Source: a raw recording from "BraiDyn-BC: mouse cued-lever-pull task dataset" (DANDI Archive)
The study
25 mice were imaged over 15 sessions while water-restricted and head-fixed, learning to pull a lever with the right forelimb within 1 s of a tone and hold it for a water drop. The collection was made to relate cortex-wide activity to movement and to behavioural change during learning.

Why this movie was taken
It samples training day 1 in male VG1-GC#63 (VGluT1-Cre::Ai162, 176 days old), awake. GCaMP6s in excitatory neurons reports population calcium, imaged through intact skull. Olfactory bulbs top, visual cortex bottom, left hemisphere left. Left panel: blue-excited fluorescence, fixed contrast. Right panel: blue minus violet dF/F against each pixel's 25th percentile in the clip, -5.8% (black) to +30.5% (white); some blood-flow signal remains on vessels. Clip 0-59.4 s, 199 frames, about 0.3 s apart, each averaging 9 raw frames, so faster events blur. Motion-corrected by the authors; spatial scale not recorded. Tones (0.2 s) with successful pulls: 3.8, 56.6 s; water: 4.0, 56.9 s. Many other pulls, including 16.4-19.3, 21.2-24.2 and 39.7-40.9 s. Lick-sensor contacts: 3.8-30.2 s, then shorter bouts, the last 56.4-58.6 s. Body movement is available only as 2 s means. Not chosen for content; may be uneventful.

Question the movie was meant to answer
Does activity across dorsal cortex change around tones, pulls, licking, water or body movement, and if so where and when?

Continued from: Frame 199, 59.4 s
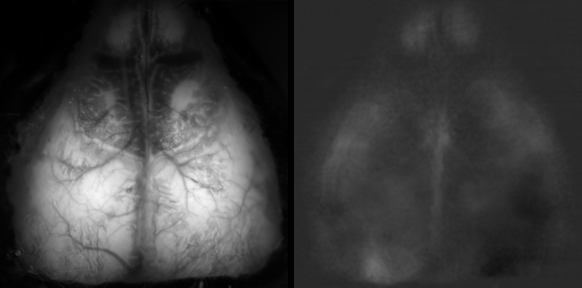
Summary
Excitatory neurons across dorsal cortex repeatedly switch between patchy activity, abrupt bilateral surges and quiet, and most surges belong to pulling. An early wave (0.6-1.2 s) followed a lone lick contact. Surges then came at or just before the onsets of pulls at 4.0, 8.4, 14.3, 16.4, 21.2, 27.5, 29.7, 34.5, 39.7, 44.1 and 48.0 s, and inside longer pull bouts at 18.9 and 23.7 s. Pull-related drive and arousal probably recruit both hemispheres together.

Many surges began in frontal motor and posterior cortex while central somatosensory cortex lagged (16.5, 39.6 s); some were posterior-weighted (8.4, 44.1, 56.1 s). Frontal activity usually faded within about 1 s, and medial parietal areas and the bulbs often stayed active longest. The deepest dips (10.2, 18.3, 22.8 s) came with less than about 1% change in the blood-flow part of the signal, so they are probably mostly reduced firing.

Posterior waves also occurred without a listed pull (25.2, 48.9 s), as did a brief frontal event (38.1 s). By 59.4 s the bulbs and left visual cortex remained raised while right posterior cortex was low.

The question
Yes for pulls, less clearly for the rest. Eleven of 17 logged pull bouts began with an abrupt surge, about 65% against 22% expected by chance, bilaterally in frontal motor, lateral, retrosplenial and posterior cortex. A left forelimb focus does not dominate, and the stronger frontal side varies. Some pulls brought only weak or gradual rises (11.5, 32.9, 51.9 s).

Reward is unnecessary, since unrewarded pulls bring similar surges, and the 56.1 s surge precedes its tone, though licking and pulling soon follow. The timing record merges pulls into bouts, so holding cannot be judged; activity faded during several bouts (22.2, 58.2 s) but lasted through 39.7-40.9 s. Licking mostly coincides with pulling and cannot be separated. Body movement, in 2 s means, tracked parietal and somatosensory activity (rank correlation about 0.6-0.8) better than frontal activity (0.3-0.5). Two rewarded trials and 0.3 s averaging cannot isolate tone or water.

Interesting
1. The bulbs often peak 0.6-1.5 s after a surge (17.1-17.4, 19.8, 42.0 s), and a lag near 0.6 s also appears in other mice and sessions. This suggests partly separate drive, perhaps sniffing or delayed feedback. The lag is fairly certain, its cause is not. Record respiration, block the nostrils, and compare full-rate blue and violet signals.

2. The map just before a surge weakly predicts the surge map (correlation about 0.28 over 14 surges, near zero when shuffled), as with left visual cortex at 39.3-39.6 s. Yet previously active sites did not gain more, so residual calcium could explain this as well as shared input adding to local activity. Confidence is low to moderate. Test it at full frame rate over many sessions.

3. Surges recur about every 2.1-2.4 s in bouts (14.4-23.7 s), alongside repeated pulling, and are much sharper here and on this mouse's day 3 than in two other day-1 mice. They could reflect vigorous pulling and arousal, or abnormal synchrony; discharges reported in other GCaMP6 lines typically spared visual cortex and were not seen in VGluT1 (Slc17a7)-Cre;Ai95 mice (PMC5604087), which weakens but does not exclude that reading. Medial frontal cortex sometimes brightens first (27.3, 43.8, 47.1 s). Combine local field potentials with pupil, face video and continuous lever position.

